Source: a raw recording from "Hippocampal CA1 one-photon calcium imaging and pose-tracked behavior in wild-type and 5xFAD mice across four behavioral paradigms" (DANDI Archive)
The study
A collection of miniscope recordings from hippocampal CA1 of freely moving wild-type and 5xFAD (Alzheimer's model) mice, in open fields and a contextual fear task, some with saline or the NMDA-receptor antagonist MK-801. It was made for asking how CA1 cells represent place, movement, objects and context.

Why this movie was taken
It is one session of many, not chosen for its content. Wild-type female F30, 11 months old, is on her first, 5-min exposure to the conditioning chamber, a week before any shock or injection in this task. Dorsal CA1 is filmed by one-photon miniscope through a GRIN lens; GCaMP6s brightens as calcium rises in active neurons. Left: fluorescence. Right: local dF/F above each pixel's 30th percentile, diffuse background removed, black 0 to white +15.2%; field-wide changes show only on the left. The clip runs 0-59.43 s, from 108 s into the session; each of 178 frames averages 10 raw frames (about 0.34 s), so faster changes are blurred. Pixels 2.5 µm; rigid motion correction, no bleaching correction. The animal is not shown; freezing was scored at 1.6-2.6, 32.2-34.2 and 36.8-37.8 s.

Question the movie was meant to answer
Where and when does local calcium signal change across the field, and does it vary with the mouse's movement or freezing?

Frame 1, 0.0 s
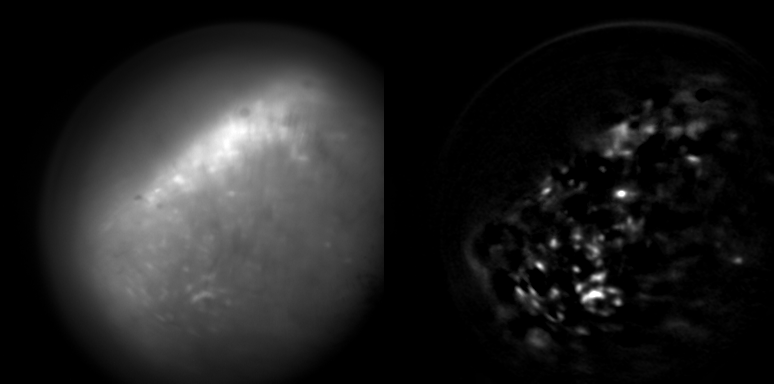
Neurons of dorsal CA1, probably mostly pyramidal cells, are being filmed through a GRIN lens while this wild-type mouse explores a chamber she entered under two minutes before the clip starts. The CAG promoter is not specific to pyramidal cells, so some interneurons may carry the sensor too. CA1 pyramidal cells combine entorhinal and CA3 input. In other recordings, many fire sparsely as place cells, in bursts that admit calcium through voltage-gated channels and NMDA receptors. GCaMP6s reports that calcium and fades over seconds, so brightness marks recent firing, not individual spikes. No shock has been given, so the session samples CA1 activity in a novel context, and any freezing here is not a response to shock.

Right now, a scattered minority of the population is active. Compact, soma-sized spots in dF/F, including one intense isolated spot, stand among much larger quiet areas. The strongest activity is a ring of bright patches around a dim centre. At roughly 100 µm across, it is too large for one soma and is probably several neighbours or their processes. Nearby elongated streaks may be dendrites or obliquely viewed cells. The bright raw band probably reflects densely labelled tissue plus out-of-focus light, since only parts of it exceed local baseline. One frame cannot tell whether these cells are rising or decaying, and uncorrected bleaching could modestly raise early dF/F.

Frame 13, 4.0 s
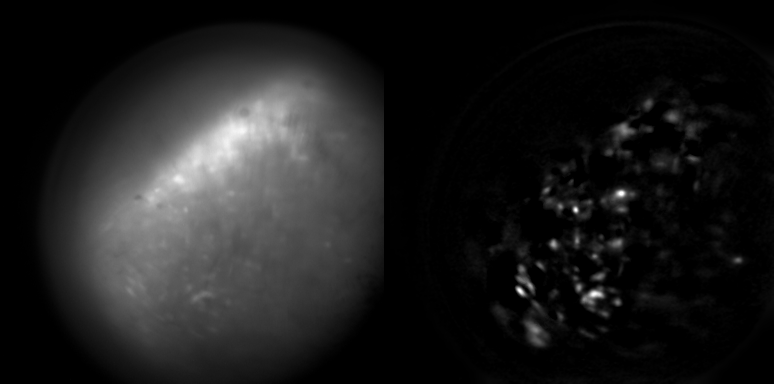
CA1 activity is shifting from one small group of cells to another rather than rising or falling together. A compact, soma-sized source left of the intense isolated cell starts to brighten by 0.7-1.0 s, climbs steeply by 2.0 s, is brightest around 2.7 s and is weaker by 4.0 s. A small burst followed by stronger firing, then calcium clearance and GCaMP6s unbinding, would give this stepped rise and slower decline. The streaks at the lower left also strengthen from about 1.0 to 2.0 s and stay bright, while a spot beside them that was active at the start fades. The broad patch below them is slightly brighter by 4.0 s.

The isolated cell looks almost steady in dF/F because it is clipped at white, but its raw excess over the surrounding tissue falls smoothly by about a quarter between 1.3 and 4.0 s. The ring weakens in the same way. Both are more easily read as slow calcium clearance after earlier firing than as continued firing, although some spikes cannot be excluded.

The new onsets begin before the freezing bout at 1.6-2.6 s, although their steepest part overlaps it, and most sources show no matching switch. Freezing therefore did not start them, and one overlap cannot separate slowing from place or chance firing.

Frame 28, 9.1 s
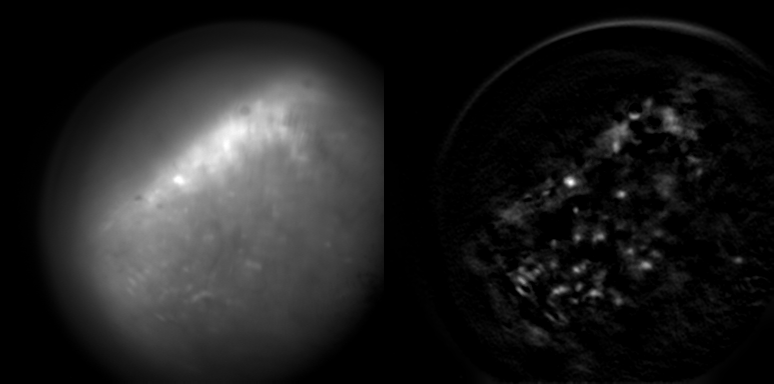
CA1 activity keeps passing between small groups of cells, now outside any scored freezing, so this turnover does not require immobility. A soma-sized source at the edge of the densely labelled band brightens in two steps: it jumps by 4.7 s, sags by about 7.1 s, then climbs again to become the strongest spot by 9.1 s, when it also stands out in raw fluorescence. The sag between the rises points to two separate episodes of firing, the second adding calcium before the first had cleared. A second cell, among the lower sources, switches on between 4.7 and 5.7 s and fades by 9.1 s, while a faint group to its right lights up by 8.1 s.

The isolated cell and its left neighbour decline steadily, as expected if firing slows or has stopped. The lower-left streaks and broad patch also weaken. The body-motion index rises to its highest value so far at 6-8 s, yet that is when the area of strong local signal is smallest in this interval, so more movement does not simply recruit more cells. These staggered onsets could reflect successive place fields, but without position data that is a guess.

The lens-edge arc at 9.1 s shows the tissue moving relative to the lens by about 5 µm, so the diffuse brightening along the band may not be firing.

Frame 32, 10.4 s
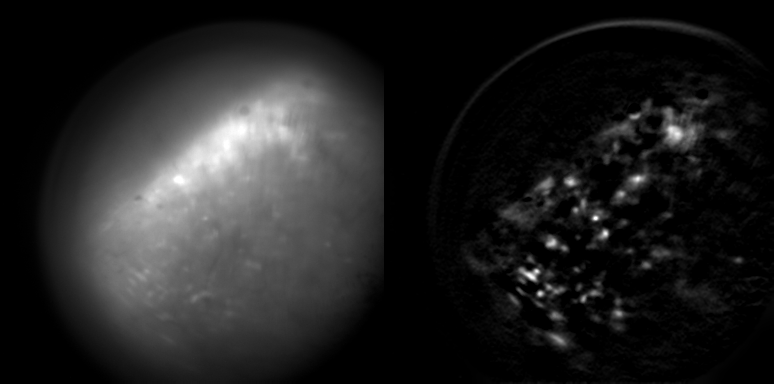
CA1 now recruits a larger group of cells within little more than a second, denser than the earlier turnover. A compact central source goes from faint at 9.4 s to intense by 9.7 s and stands out in raw fluorescence, as expected if a spike burst rapidly loaded it with calcium. The patch at the far end of the densely labelled band and a round source beside the lower-left streaks rise together with it. Other cells follow: one beyond the centre climbs from 9.7 to 10.4 s, and two more strengthen by 10.4 s.

The local rises are selective, since the band-edge cell dims and the group at lower right fades. They sit on a field-wide increase, however: raw fluorescence across the tissue climbs by about 5% between 9.1 and 10.4 s, which the local dF/F removes. Summed activity in neuropil and out-of-focus cells is a likely source, so shared CA3 or entorhinal drive is plausible. The staggered onsets argue against a single sharp-wave ripple, which typically lasts about a tenth of a second.

No freezing is scored, and the body-motion index has fallen since 6-8 s, so a surge of movement does not explain the recruitment; a change of place or posture could. The tissue is displaced about 5 µm relative to the lens from 9.1 s, so the streaks' paired bright and dark edges could partly reflect residual motion.

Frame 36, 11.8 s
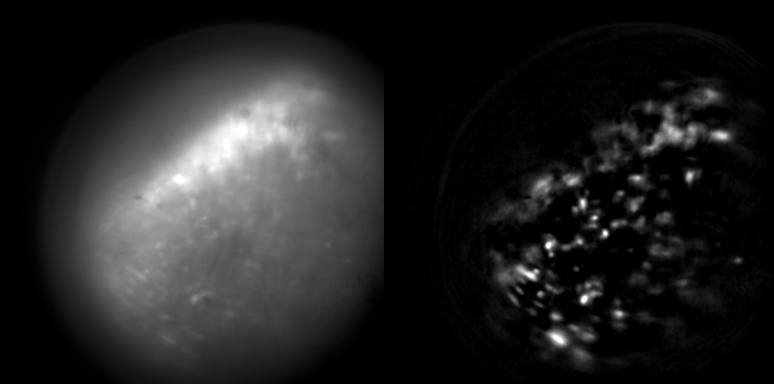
CA1 activity spreads further, with new cells joining in sequence while most of those recruited earlier stay bright. A source between the central cell and the densely labelled band jumps from faint to strong within one frame, by 10.7 s, then holds. The cell to the left of centre climbs over the same period. Two sources on the far side of the centre strengthen through 11.4 s, and a compact lower cluster intensifies last, by 11.8 s. The central cell and the source beyond it dim slightly, so this is still turnover.

Slow GCaMP6s decay probably adds to the crowding, because cells that have stopped firing stay visible alongside new ones. Onsets more than a second apart favour changing input over one synchronous event. The body-motion index is low and falling here (128, then 98), so vigorous movement is not driving it; place, posture or arousal could be, but none is recorded.

The whole tissue is also brighter: raw fluorescence peaks at 11.8 s, about 8% above 9.1 s. The lens-edge arc fades by then as the tissue returns to its usual position, and the earlier 5 µm displacement would change brightness by only 1-2%. The field-wide rise is therefore mainly something else, most likely diffuse calcium signal from neuropil and out-of-focus cells, though a blood-flow change cannot be excluded.

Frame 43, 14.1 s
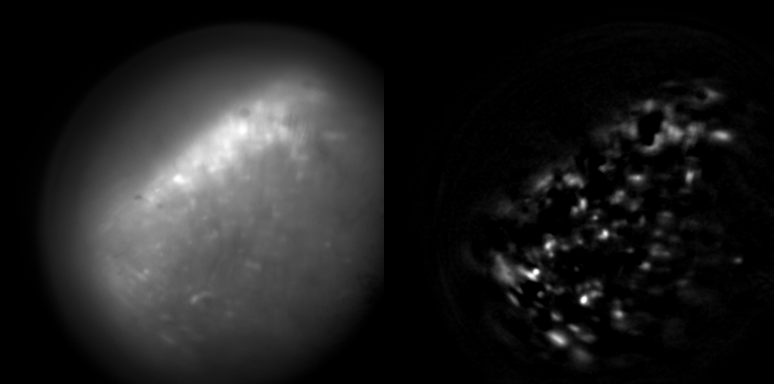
CA1 activity is now thinning out: recruitment has mostly stopped, and the cells that joined in the preceding seconds are fading at different rates. The left-of-centre cell and the sources near the band dim gradually over about two seconds, and the original central cell loses about half its local signal, as expected if firing falls and GCaMP6s slowly releases calcium. The cell beyond the centre that climbed at 10.4 s holds up better and the lower cluster stays strong, so those cells probably fired again or carried larger calcium loads.

One clear exception is a compact source at the inner end of the lower-left streaks, which strengthens between 12.4 and 13.4 s while the adjoining streak weakens. This separation suggests that at least two cells or processes contribute there. A faint source beyond the centre also rises slightly by 14.1 s.

Raw fluorescence across the field falls back at the same time, so the thinning affects the diffuse signal as well as single cells. No freezing is scored, though the body-motion index is low (about 97), so this decline happens in a quiet but not frozen mouse. The band's diffuse signal fades and its dark gap widens in step with that wider fall.

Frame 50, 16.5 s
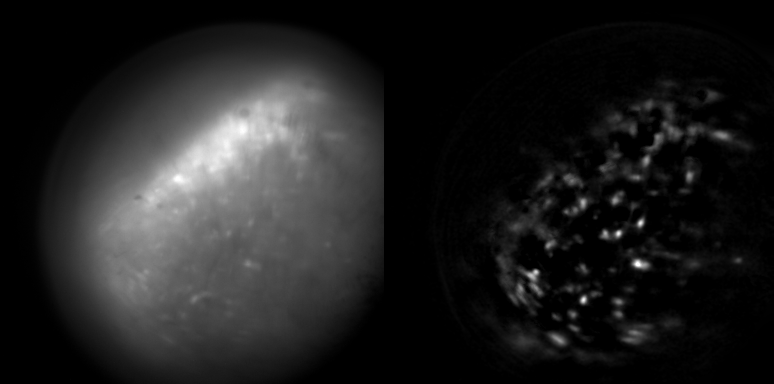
CA1 turnover resumes: a few cells near the centre start firing as the previously active group keeps fading. The source beyond the centre, faint at 14.1 s, climbs steadily from 14.8 s to become the brightest spot by 16.5 s, and it also stands out in raw fluorescence. Such a climb over nearly two seconds suggests repeated bursts outpacing calcium clearance. A compact cell between it and the band strengthens from 15.4 s. A third emerges at 15.8-16.1 s immediately beside the cell recruited beyond the centre at 10.4 s, and overtakes it as that earlier cell dims, so neighbouring cells can be active at different times. The original central cell is nearly back to baseline, and the lower cluster and left-of-centre cell also weaken.

No freezing is scored; new place-related input is possible but untested. The lower-left streaks split into finer parallel lines around 15.4 s, as an edge crescent and diffuse haze appear, so tissue shift or refocusing probably contributes there. The compact onsets continue to grow as the crescent fades, which favours firing.

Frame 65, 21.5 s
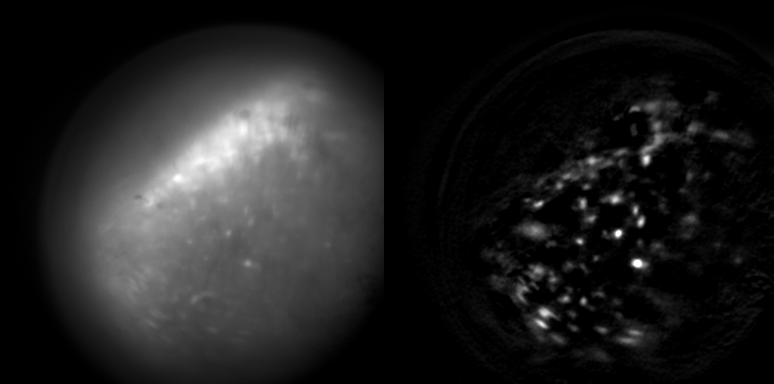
CA1 now holds a small set of cells near the centre and then drives several of them again at about 20.5 s. The source beyond the centre looks uniformly intense because it is clipped at white, but its raw fluorescence climbs to about 18 s, nearly levels, then rises again after 20 s. The cell beside it, which had just overtaken its older neighbour, levels off by 17.1 s and jumps by about a quarter at 20.5 s. A source at the inner edge of the band's far end peaks near 17.1 s, decays, and rises again at the same moment. A previously silent cell near the compact one nearest the band also appears then. Shared input reaching several cells within about a third of a second would explain this better than separate place fields, and it adds to calcium not yet cleared from earlier firing.

Other cells are more transient. One between the centre and the band brightens by 17.5 s, peaks near 18.1 s and is much weaker by 20.8 s. The compact cell nearer the band strengthens by 18.1 s, then dims.

No freezing is scored and the body-motion index stays modest (118, 189, then 89), so neither movement nor freezing obviously marks the renewed firing. From 20.1 s the tissue shifts about 4 µm relative to the lens; the band's sharp edge, the broad patch and the rearranged streaks may partly reflect that, but the compact rises are too large to.

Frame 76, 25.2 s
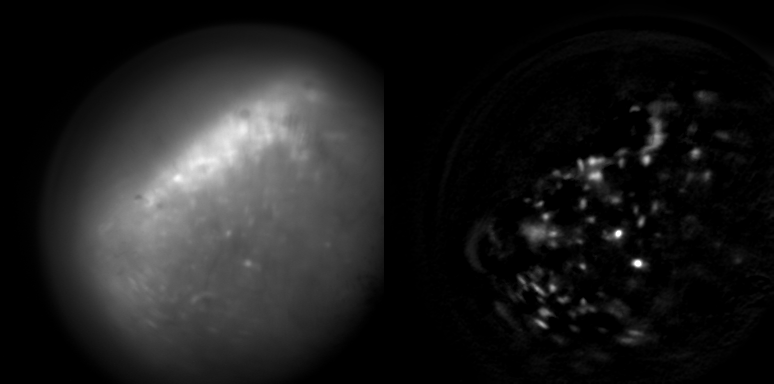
CA1 activity narrows: the cells that fired again near 20.5 s are now mostly clearing calcium as many of their neighbours fall quiet. The source beyond the centre still looks intense, but only because the display clips it. In raw fluorescence it peaks near 21.5 s and then loses about a fifth of its signal by 25.5 s, so new firing has probably slowed. The cell near it declines until about 23.5 s and rises slightly to 25.2 s, which suggests a weak further burst. Slow decay from a large calcium load, rather than continuous firing, can account for most of their persistence.

Around them, a cell near the original central one strengthens briefly at 22.2 s and is much weaker by 25.2 s. The left-of-centre source and the pair near the centre also weaken, while the lower-left streaks peak near 22.2 s and then decline, consistent with reduced firing and calcium clearance. In contrast, a source just inside the band gradually strengthens.

No freezing is scored and the body-motion index rises to 211-256, so the narrowing happens while the mouse moves more. From 23.5 s an edge crescent appears as the broad patch extends inward, so tissue shift or refocusing may contribute there and to the faint new spots nearby at 25.2 s.

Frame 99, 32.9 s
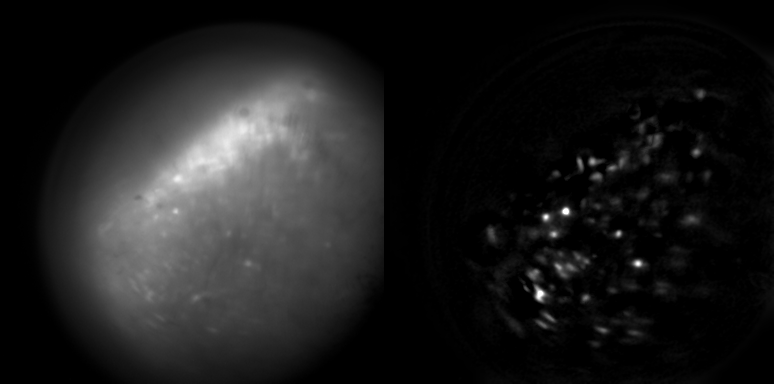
CA1 activity is passing from the two long-active cells near the centre to a group nearer the densely labelled band and the lower-left streaks. A compact cell between the broad patch and the band switches on between 26.5 and 27.2 s, loses much of that signal by 30 s, then becomes intense by 31.9 s and stands out in raw fluorescence. The partial decay between the two rises points to two separate bursts, the second stronger. Its neighbour, already moderately active, strengthens in the second phase. Meanwhile the cell beside the older central pair fades markedly, and the source beyond the centre dims but persists, as expected if firing slows and calcium clears slowly.

The second rise begins while the mouse is slowing: the body-motion index drops from 276 at 28-30 s to 111 and then 37. Freezing is scored only from 32.2 s, when these cells are already bright, so the bout itself did not start them; the preceding slowing, or the place where she stopped, could contribute.

A small elongated patch present by 27.9 s grows into a mottled cluster, and the streaks condense into a bright spot by 31.9 s, together with the compact cell's second burst. These could be neighbouring cells or processes, but the streaks' rearranged edges leave tissue shift possible.

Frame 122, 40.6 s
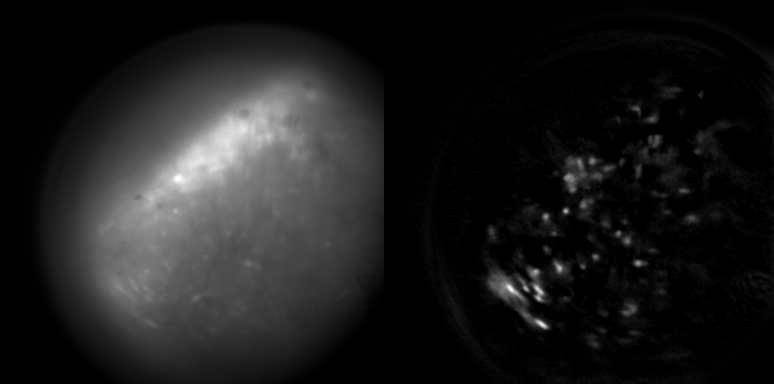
CA1 activity keeps shifting, from the compact cells near the band toward the lower-left streaks and a source just inside them, while the mouse stays unusually still (body-motion index 37-95). The strongly active cell near the band halves over about seven seconds, with no clear second rise, and its neighbour fades too. Decays of several seconds are common in this mouse, so slow clearance could explain this without continued firing. A third cell just below them re-brightens between 34.2 and 35.6 s, then fades, consistent with a short burst. The mottled cluster breaks up, leaving a compact source that peaks near 39.3 s. The source beyond the centre persists before dimming clearly by 40.6 s.

The inner streaks strengthen by 35.6 s, between the freezing bouts. At 36.9-37.6 s, in the second bout, the soma-sized cell at the band edge that was prominent near 9 s switches on again from near baseline, suggesting a new burst. A lower streak and a broad outer patch also rise then. Several local rises therefore coincide with the second bout, but the first has no such group and the signals outlast the bout, so one coincidence does not show that freezing drove them.

The outer patch and the diffuse signal along the band are too large for single somata. Overlapping processes or out-of-focus cells could produce them, and small residual motion may contribute.

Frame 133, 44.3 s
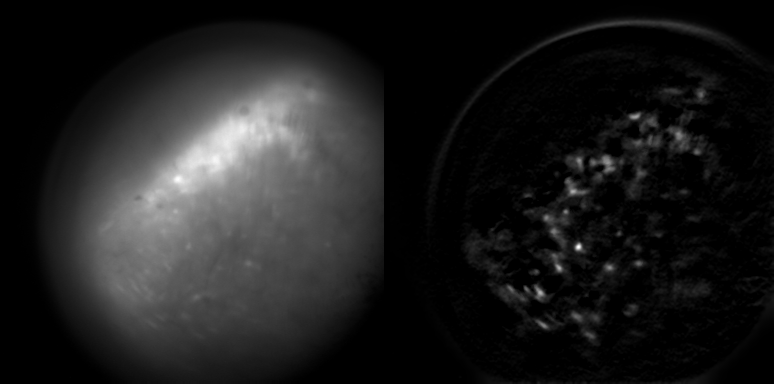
CA1 activity wanes over three seconds, then a new compact cell starts firing abruptly. The outer patch and lower-left streaks fade progressively through 43.6 s. An inner streak brightens briefly near 42.0 s before weakening, so at least one cell or process there probably fired again. Most spots near the centre dim too, consistent with less firing and calcium clearance, while sources along the band strengthen modestly around 42.3 s.

Between 43.6 and 44.3 s, a source between the streaks and the centre goes from faint to the brightest in the field, and a weaker one appears beside it. The sharp rise in a soma-sized spot, also discernible in raw fluorescence, suggests a spike burst. No freezing is scored, so the onset does not require immobility; a place response remains a guess.

At 44.3 s the lens-edge arc returns strongly as the band's patches rearrange, so tissue shift probably contributes to those and to some streak dimming. It less easily explains the isolated compact onset.

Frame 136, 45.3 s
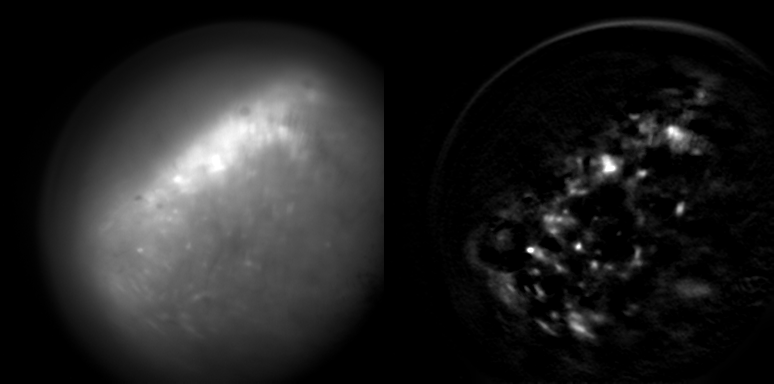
CA1 recruits another distributed group of cells within about a second, resembling the burst of recruitment near 10 s. A compact source between the previous interval's new cell and the lens margin emerges at 44.7 s and is intense by 45.0-45.3 s. It becomes distinct in raw fluorescence too, as expected when a spike burst rapidly loads one cell with calcium. Two patches in the densely labelled band climb steadily from 44.3-44.7 s and probably combine several neighbouring cells. A narrow source on the far side of the centre follows at 45.0 s, and the lower cluster strengthens. The cell that fired at 44.3 s brightens a little further, then dims slightly.

The whole tissue brightens at the same time: raw fluorescence climbs by about 8% within this second, which the local dF/F removes. As near 10 s, neuropil and out-of-focus cells are the likely source, so single-cell bursts and the wider network signal rise together. The staggered onsets suggest widespread changing input rather than one ripple.

No freezing is scored and the body-motion index is only moderate (168), so neither immobility nor a surge of movement is required. The tissue sits about 4 µm from its usual position under the lens, fairly steadily, which would change brightness by only 1-2%. Dark zones beside bright sources may reflect background removal, so they are not evidence of inhibition.

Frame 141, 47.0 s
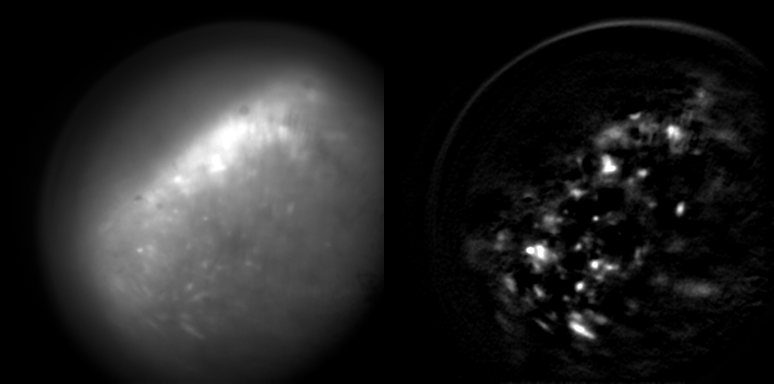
CA1 recruitment continues, now mostly through small compact sources in and below the centre, so the group that formed near 45 s keeps growing while its first member fades. A small source between the centre and the band appears by 45.7 s and persists, as one below it strengthens. Another, nearer the lower cluster, climbs steadily from 45.7 to 47.0 s, suggesting repeated bursts. The intense cell near the lens margin holds, and the tissue touching it brightens until a second spot stands out by 47.0 s, also in raw fluorescence. This is probably a neighbouring cell firing, though a process of the first cannot be excluded.

The 44.3 s cell loses about a third of its local signal over the interval, consistent with calcium clearance after its burst, but it is still visible. The far-side narrow cell peaks by 46.0 s and then dims slightly. Raw fluorescence across the tissue levels off by about 45.7 s and stays high, so the field-wide rise is over while individual cells are still joining.

The lens-edge arc nearly vanishes at 46.0 s and returns while these compact sources persist, which favours firing over tissue shift. The fading crescent at the lens margin is less certain. No freezing is scored.

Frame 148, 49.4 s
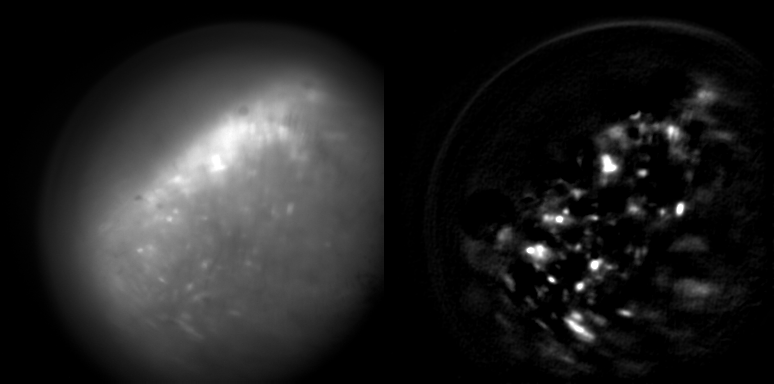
CA1 keeps its recently recruited group largely active while a few new cells join, so turnover now works by replacing individual members. A compact source between the lens-margin pair and the band emerges at 48.3 s from a faint patch and is intense by 48.7-49.4 s, also distinct in raw fluorescence, suggesting a spike burst or rapid series of bursts. A smaller one below the pair appears alongside it, and another near the lower cluster follows by 49.0-49.4 s. The far-side narrow cell, steady until 47.7 s, brightens from 48.3 s, so it probably fired again.

The lens-margin pair strengthens until about 47.7 s, then shrinks back to two separable spots, which supports two neighbouring cells whose calcium is now clearing. A small central source and a column of faint spots below it also fade.

The source just inside the band stays bright throughout, implying continued firing. No freezing is scored. The arc changes little after 48.3 s, favouring activity for the compact onsets, but the far-side broad patches are probably out of focus and remain uncertain.

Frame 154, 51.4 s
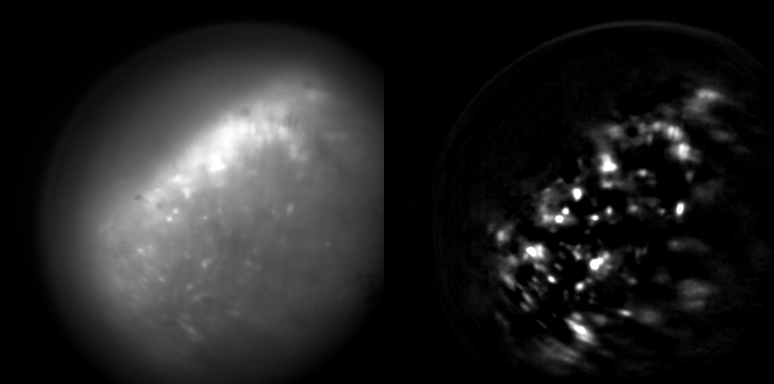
CA1 adds another wave of members while most of the group recruited since 45 s keeps its signal, so active cells accumulate more than they replace one another. By 51.4 s the area of strong local signal is the largest so far. A source between the cell that joined at 48.3 s and the bright one just inside the band stays moderate until 50.4 s, then becomes compact and intense by 51.0 s. It also emerges in raw fluorescence, as expected of a spike burst. Two small sources toward the centre follow by 51.0-51.4 s. The bright source near the lower cluster gains a lobe on one side by 51.0-51.4 s, probably a neighbouring cell or process. A patch at the inner edge of the band climbs from 50.7 s.

Part of the crowding is slow decay. The far-side narrow cell still looks saturated, but its raw signal has levelled off and begins to fall after about 50.4 s, so its recent firing has probably slowed.

No freezing is scored, and the body-motion index is unremarkable (127-151), so this crowding does not need vigorous movement; place, posture or arousal remain untested.

A crescent at the lens margin comes and goes between 50.0 and 51.0 s, so tissue shift may explain the rearranged streaks there, but less easily the staggered compact onsets.

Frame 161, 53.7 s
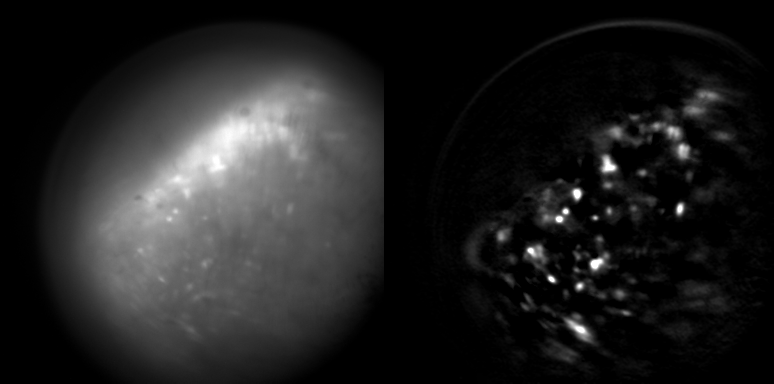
CA1 recruitment pauses and the accumulated group begins to thin, with no strong new member joining over these two seconds. The two small sources toward the centre that joined last fade gradually from about 52.0 s, consistent with brief firing followed by calcium clearance. The lens-margin pair shrinks further, its second spot fading more than the first.

The cells that joined near 48.3 s and the far-side narrow cell still look intense, but only because they are clipped at white. In raw fluorescence they fall steadily, the far-side cell by about 15%, so they too are mostly clearing calcium rather than firing strongly. The one that joined near 51.0 s has stopped rising. An exception is the compact source below the lens-margin pair, which recovers between 52.4 and 53.1 s and so probably fired again. The lobe beside the bright source near the lower cluster also brightens slightly around 52.7 s before weakening, supporting a separate neighbouring cell or process.

This thinning happens as the mouse becomes more active: the body-motion index rises from about 150 to 409 with no freezing scored. More movement therefore does not raise local activity here. The lens-edge arc and margin crescent strengthen by 53.4-53.7 s, so tissue shift may contribute to streak dimming and the faint spot above the lower cluster.

